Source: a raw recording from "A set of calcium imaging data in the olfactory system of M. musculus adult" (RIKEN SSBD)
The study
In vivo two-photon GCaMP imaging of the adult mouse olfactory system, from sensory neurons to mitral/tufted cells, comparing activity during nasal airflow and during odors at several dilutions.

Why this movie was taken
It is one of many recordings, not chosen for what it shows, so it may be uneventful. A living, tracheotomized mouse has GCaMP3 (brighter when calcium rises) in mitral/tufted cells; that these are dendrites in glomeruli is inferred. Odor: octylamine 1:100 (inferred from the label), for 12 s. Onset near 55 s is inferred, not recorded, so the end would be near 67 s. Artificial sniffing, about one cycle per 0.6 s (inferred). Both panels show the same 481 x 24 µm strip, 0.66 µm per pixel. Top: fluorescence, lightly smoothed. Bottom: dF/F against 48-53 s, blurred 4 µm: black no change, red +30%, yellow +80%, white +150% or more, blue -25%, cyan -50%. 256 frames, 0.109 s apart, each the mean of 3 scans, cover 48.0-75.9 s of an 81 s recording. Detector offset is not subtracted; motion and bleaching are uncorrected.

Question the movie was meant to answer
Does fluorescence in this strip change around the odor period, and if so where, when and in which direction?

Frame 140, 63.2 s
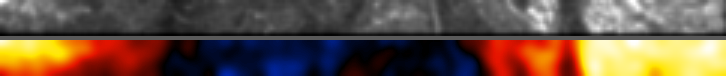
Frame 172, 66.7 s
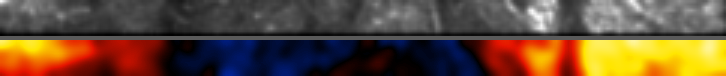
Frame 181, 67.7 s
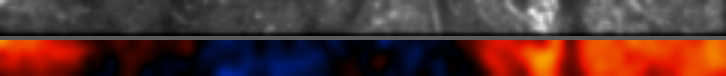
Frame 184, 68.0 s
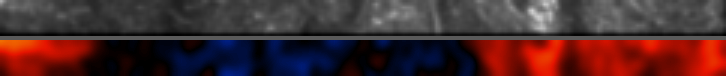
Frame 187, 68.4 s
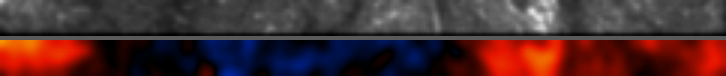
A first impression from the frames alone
Late in the odor, one glomerulus-sized patch answers only some sniffs while its neighbour answers every one. Seen: after its 80-90% peak the first patch wanes, then refills to about 40% at 64.5 s and 66.3 s, up to the same border, falling to about 10-20% in between. The rebounds are 1.8 s apart, about three sniffs of 0.6 s. An earlier, weaker refill occurs near 61.0-61.5 s. Known: adapting input would normally shrink on every sniff, and local inhibition shapes tuft input. Inference: this looks like response skipping, as if the tufts or their receptor axons need several cycles to recover, or as if a slower local inhibitory or bursting cycle gates the sniff drive. Two clear rebounds do not establish a 3:1 rhythm.

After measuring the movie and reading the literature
One glomerulus answers steady sniffs unevenly
In four of four recordings of one spot in a mouse's olfactory bulb, one glomerulus-sized patch varies its response from sniff to sniff far more than noise allows, while a large patch nearby stays regular; why is not known.

During a steady 12 s odor most responding patches in this strip ripple once per artificial sniff, about every 0.605 s. The early-responding patch beside the dim gap is different. Late in the odor it jumps to 0.69 at 64.5 s, sinks to 0.13 at 65.4 s and jumps to 0.66 at 66.3 s, against baseline noise of 0.026. The whole patch moves together, stops at its border, and its outer neighbour is falling at that moment.

First, what went against the claim. Calling this 'skipping' is not supported by counting failures: 12 of 60 sniffs fall below the no-odor threshold, but a constant response buried in the same noise gives about 11 of 60. Late in the odor 9 of 28 fail against 0 of 26 in the outer neighbour, yet two other structures also fail often. The neighbour is uneven too in trial 13, and one right-side structure in trial 14. Airflow was not recorded.

What stands is excess variability. In 4 of 4 same-odor trials the patch's sniff-to-sniff spread (CV 0.51-0.72) exceeds every one of 500 constant-response simulations; the large right patch exceeds its range in 0 of 4. The simulations use the real frame rate, so sampling does not explain it. A strong late rebound recurs in only 1 of 3 other trials.

The spacing of about three sniffs is not a rule: large events lie 1.8 to 5.8 sniffs apart, and serial correlation at three sniffs is marginal and uncorrected. The 13 large events are tied to sniff phase (p 0.0003), so sniffs trigger them. Their timing is not shared across trials (r 0.12, p 0.12), whereas the right patch repeats at 0.88.

The cause is untested. My best inference, about 40%, is that each sniff recruits this glomerulus's tufts together but unreliably. In slices, excitatory cells of one glomerulus share long-lasting depolarizations that often fail (PMC6709216). Against it, amplitudes look graded. Fluctuating local inhibition, about 25%, would look the same, and input or airflow fluctuation remains possible.

The record has no paper text; the probable source, Iwata et al. 2017, could not be opened, so whether it shows this is unknown. In vivo papers opened describe glomeruli that follow, adapt, facilitate or decouple (PMC8059884) or fluctuate together (PMC3610170); in the passages read none shows this. It is one patch in one field with one odor: a repeatable irregularity, probably a new example of known glomerular behaviour. Receptor-axon imaging with recorded airflow would decide.

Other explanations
1. Waxing and waning local inhibition gating steady input, 25%. For: fits graded amplitudes; a central quiet strip falls 8-10% during odor. Against: no visible counter-signal; inhibition not imaged. These data cannot separate it from the best explanation.
2. Irregular airflow or odor delivery, 13%. For: no airflow record; sniff amplitude correlates weakly with the outer neighbour (rho 0.29, p 0.03, one of four tests, uncorrected); slow residuals correlate positively with several patches in trials 15, 14 and 11 (0.18-0.50), though also -0.29 and -0.23 with two patches in trial 13. Against: right patch regular in 4 of 4 trials and uncorrelated in sniff amplitude (rho -0.09); R1 0.02, R2 -0.12.
3. Fluctuating receptor-axon input, 10%. For: glomerular habituation is largely peripheral (PMC4585128). Against (inference): independent failures in many axons should average out.
4. Fixed 3:1 skipping or a pacemaker near one third of the sniff rate, 7%. For: 1.75 s here; lag-3 serial correlation 0.13, p 0.046; sub-sniff spectral peaks at 0.59-0.71 Hz appear in all four trials (strongest apart from slow trend in trials 13 and 15). Against: one of four lags, uncorrected; strongest peak is 0.30 Hz in trial 14 and the sniff rate in trial 11; event intervals 1.8-5.8 sniffs.
5. Motion, noise, averaging or display artefact, 2%. Each frame averages 3 scans and there are 5.5 frames per sniff, which can jitter apparent peaks; the simulation includes this frame rate and still gives CV at most 0.44, and other patches share the sampling. Averaging would blunt, not create, events lasting 4-6 frames. The dF/F map is blurred 4 um, but traces came from the top panel. The strip is 24 um high, so the rest of the glomerulus is unseen; the excerpt covers the whole inferred odor period.

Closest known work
Nearest opened: PMC6709216, rat slices: excitatory cells of one glomerulus share coincident long-lasting depolarizations, not shared with other glomeruli, with numerous failures under some stimulus conditions. Same: glomerulus-restricted, whole-unit, unreliable. Differs: slice, electrical stimulation, no odor or sniffing. Left as new: an in vivo, sniff-by-sniff example during constant odor, if the mechanism is the same, which is untested.
PMC8059884 (opened): glutamate imaging on mitral/tufted dendrites; successive inhalations facilitate, adapt or suppress, and coupling to inhalation falls at higher concentration. Same: glomerulus-specific departures from steady sniff following. Differs: glutamate rather than calcium; no irregular whole-glomerulus responses in the passages read.
PMC8664379 (opened): glomerulus-wide depolarizations sometimes evoked by one external tufted cell; slice.
PMC3610170 (opened): anesthetized mitral/tufted responses clearly sniff-locked; awake trial-to-trial fluctuations shared across glomeruli. Differs: here one patch varies alone.
PMC4254087 (opened): mitral cells burst asynchronously over more than 100 s.
PMC7378796 (opened): sniff-locking; no skipping in passages read.
PMC4585128 (opened): habituation mainly peripheral.
PMC6597857, PMC6175855 (opened): no match in passages read.
Carlson 2000, PMC6772924: could not be opened.

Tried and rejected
Skipping by failure count: 12 of 60 sniffs below threshold, about 11 of 60 simulated for constant responses; rejected as evidence. 3:1 rhythm: lags 1-4 with 3,000 shuffles, spectra and intervals; not supported. Free-running timing: rejected by phase locking, p 0.0003. Same times in every trial: 66.27 s recurs in trials 13 and 14, but mean cross-trial r is 0.12, p 0.12, while the same measure gives 0.88 for the right patch. Shared drive: mixed, see rivals. Pacemaker without odor: sniff-rate amplitude in the patch 0.004-0.021 before and after odor, while the same measure finds 0.105-0.121 in the outer neighbour after odor. Push-pull with the neighbour: fast correlation -0.28, -0.03, 0.17, -0.09, not consistent. Spill from the neighbour: excluded by the border profile.

